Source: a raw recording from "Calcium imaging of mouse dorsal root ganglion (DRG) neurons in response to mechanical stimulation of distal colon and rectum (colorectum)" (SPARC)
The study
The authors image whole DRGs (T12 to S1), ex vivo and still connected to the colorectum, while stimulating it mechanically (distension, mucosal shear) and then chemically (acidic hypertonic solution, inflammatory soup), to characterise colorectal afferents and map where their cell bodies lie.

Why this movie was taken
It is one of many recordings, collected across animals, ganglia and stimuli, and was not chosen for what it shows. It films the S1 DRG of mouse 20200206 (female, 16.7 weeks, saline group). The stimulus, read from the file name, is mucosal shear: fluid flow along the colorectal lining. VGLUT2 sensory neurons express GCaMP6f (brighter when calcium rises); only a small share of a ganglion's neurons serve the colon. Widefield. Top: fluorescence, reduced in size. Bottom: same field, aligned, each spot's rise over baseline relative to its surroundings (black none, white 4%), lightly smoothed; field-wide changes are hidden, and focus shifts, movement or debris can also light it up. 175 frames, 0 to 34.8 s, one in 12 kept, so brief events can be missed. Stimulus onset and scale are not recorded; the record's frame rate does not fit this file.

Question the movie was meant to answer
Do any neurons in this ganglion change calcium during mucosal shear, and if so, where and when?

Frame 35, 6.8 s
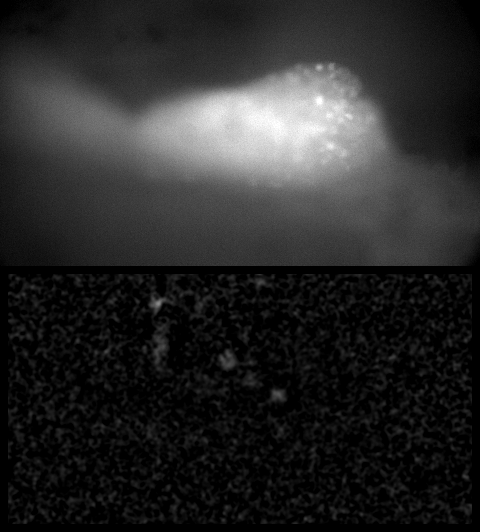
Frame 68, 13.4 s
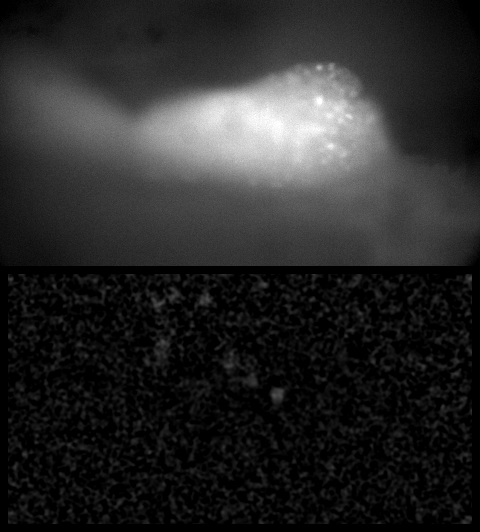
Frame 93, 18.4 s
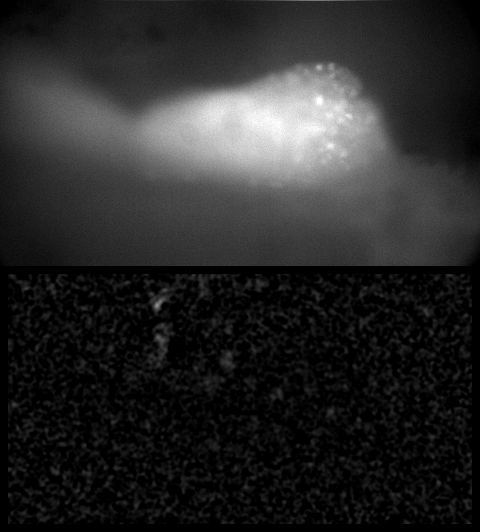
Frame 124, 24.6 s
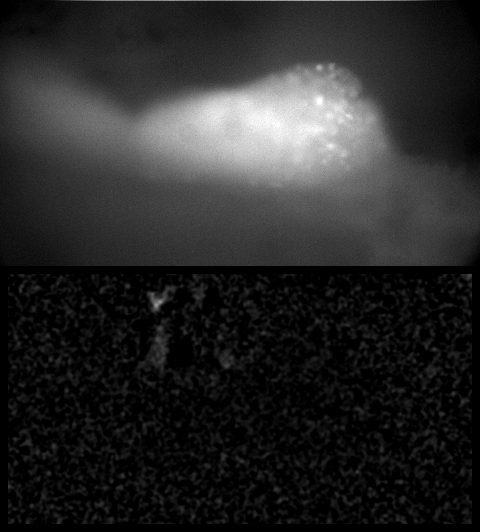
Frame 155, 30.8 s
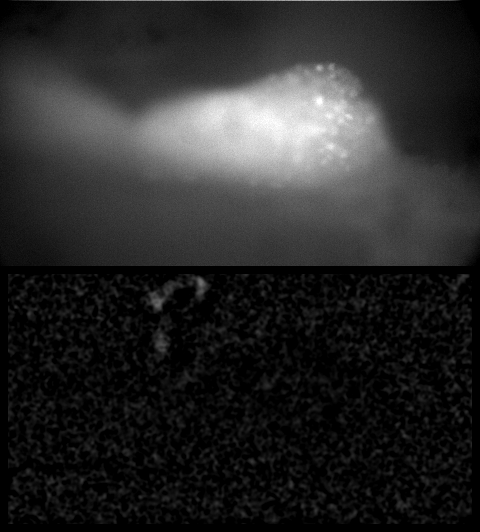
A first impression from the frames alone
The rocking slows and strengthens just as the neurons decline, so the stimulus may not have been constant. Seen in the kymograph: bright bands come about every 1.1 s from about 8 to 13.5 s, stretch to roughly 1.3, 1.6 and 1.9 s between about 13.5 and 18.2 s, then settle near 1.2-1.4 s until about 26-27 s, and they are generally brighter after about 18 s. The middle site falls to half at 15.2-15.6 s, inside the slow stretch. The earlier notes treated the displacement as unchanged and favoured adaptation. Inference: a changed flow pattern (hand-driven flow, a slipping pump or gut contraction) could also lower firing. The lack of recovery when the faster rhythm returns still fits adaptation or fatigue. A fixed-speed pump would not be expected to vary this much.

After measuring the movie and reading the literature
Uneven gut rocking does not explain neuron decline
While fluid flowed through a mouse colon, the attached ganglion rocked with an uneven rhythm, but four of four measurable nerve cells also faded in a repeat run without that rocking, so the rhythm change is not needed to explain their decline.

First, what could not be tested: flow and pressure were not logged, and only one frame in 12 was available. The cause of the rocking, and whether it hides a faster rhythm, stay open.

Colon-serving neurons in this S1 ganglion brighten when fluid runs through the gut, then fade. The reader saw that the ganglion also rocks, that the rocking slows as the middle neuron fades, and asked whether the stimulus had changed.

The slowing is real in the kept frames. Cycles last about 1.0-1.2 s until 14 s, then 1.48, 1.82 and 1.73 s, then mostly about 1.2 s until motion stops near 27 s; a second tracker agrees. It was measured on the fluorescence panel, so the smoothing and contrast of the lower panel did not make it, and a steady 1.7 Hz wobble argues against lost frames. The 'strengthening' is half right: rocking dips at 10-14 s and recovers with the slow cycles.

So the load was not constant. The shift is in the distension direction and, on a crude gauge from one distension run, falls among its lower steps. Three S1 shear runs show three patterns: rocking, nearly steady, and one slow wave. The pump argument does not apply to the published device, which uses valve-gated hydrostatic columns. Pulsing outflow and gut contraction both remain possible.

The link to the neurons mostly fails. Only 1 of 6 sites clearly halves inside the slow stretch. In the run without rocking, 4 of 4 measurable sites, the middle one included, also fall below half, while 65 placebo spots do not decline. Over 15 cycles the middle site follows neither period nor amplitude. Two other sites seemed to follow amplitude, but this vanished without the first three cycles.

Evidence the other way: the run without rocking still sags slowly by about 20%; in the slow-wave run the middle neuron falls just after the wave ends; and (246,90) stays above half in two of three runs. A changing load therefore cannot be excluded as a contributor.

Adaptation is the ordinary, inferred explanation, in keeping with the brief bursts of mucosal afferents and the adapting muscular afferents in a review. It rests on one ganglion and one clean control run. The nearest paper, PMC7991386, treats movement as an artefact and, where read, does not analyse its rhythm. What is left is methodological: repeats of one nominal stimulus can differ mechanically, and displacement shows it. Full-rate frames with logged pressure and outflow would settle the cause.

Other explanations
1. Changed flow or pressure lowered the middle site's firing (about 20%). For: half-fall inside the slow stretch; in lyr2_3 the fall follows a displacement drop. Against: fall in lyr1_3 without rocking; no cycle-wise relation; mean displacement rises slightly (0.69 to 0.77 px) while the signal disappears. Flow itself was never logged.
2. Some other cells follow rocking amplitude (about 10%). For: 2 of 6 sites, (224,89) rho 0.64 and (204,112) rho 0.75, exceed about 98% and 100% of 65 placebo spots. Against: dropping the first three cycles leaves rho 0.28 and 0.24 (p 0.38, 0.44), so it is an onset coincidence.
3. Rocking from gut contraction against flow (about 45%). For: wandering period; the slow wave in lyr2_3; 2021 Krebs recipe lists no nifedipine, the 2019 one does. Against: no such rhythm in 2 of 2 distension runs; drug use in this mouse unknown.
4. Rocking from valve, outflow, bubble or pellet instability (about 45%). For: starts and stops with flow, differs between runs. Against: no direct record.
5. Pump rhythm in the shear line (about 5%). Against: published drive is hydrostatic columns with valves; absent in 2 of 2 other S1 shear runs.
6. Aliased faster rhythm (about 15%, can combine with 3-5). Not testable.
7. Lost frames: made unlikely by the steady 1.7 Hz wobble.

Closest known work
Nearest opened: PMC7991386, same preparation and stimuli; reports and corrects ganglion motion but does not use it to judge stimulus constancy. Left as new: only that three nominally equal shear runs of one ganglion had different displacement patterns, a methodological detail.
PMC6513768 (opened): same lab and flow, with nifedipine; likens luminal shear to fine mucosal stroking; no rocking analysis.
PMC6288476 (opened), review: mucosal afferents give brief bursts to stroking; pelvic muscular afferents adapt more slowly than splanchnic ones to maintained distension. Makes adaptation the ordinary expectation; no pulsatile flow.
PMC8355373 (opened): junction potentials at 1.2-1.9 Hz in fluid-distended mouse colon; electrical, different preparation; shows only that such rhythms exist in gut.
PMC3791392 (abstract only): stretch-activated spinal afferent endings in mouse colon.

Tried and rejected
Against my reading or unhelpful: lyr2_3 is confounded by its slow wave; lyr1_3 sags slowly. (326,137) in lyr1_3 steps down at flow onset, probably focus or motion, and (247,109) there is too weak early (0.42%); both were left out of its 4 of 4. Cell tracking of rocking amplitude, in my first draft a lead, failed when the onset cycles were dropped. High-pass cross-correlation with displacement: at most 0.34, no consistent lag. Single-pass tracking replaced by iterative and phase-correlation tracking. Edge and dust sites discarded by eye. Scripts in checks failed partly or wholly and were completed later. L5 gave no usable period. Searches on collapsible tubes and colonic ripples were not decisive.

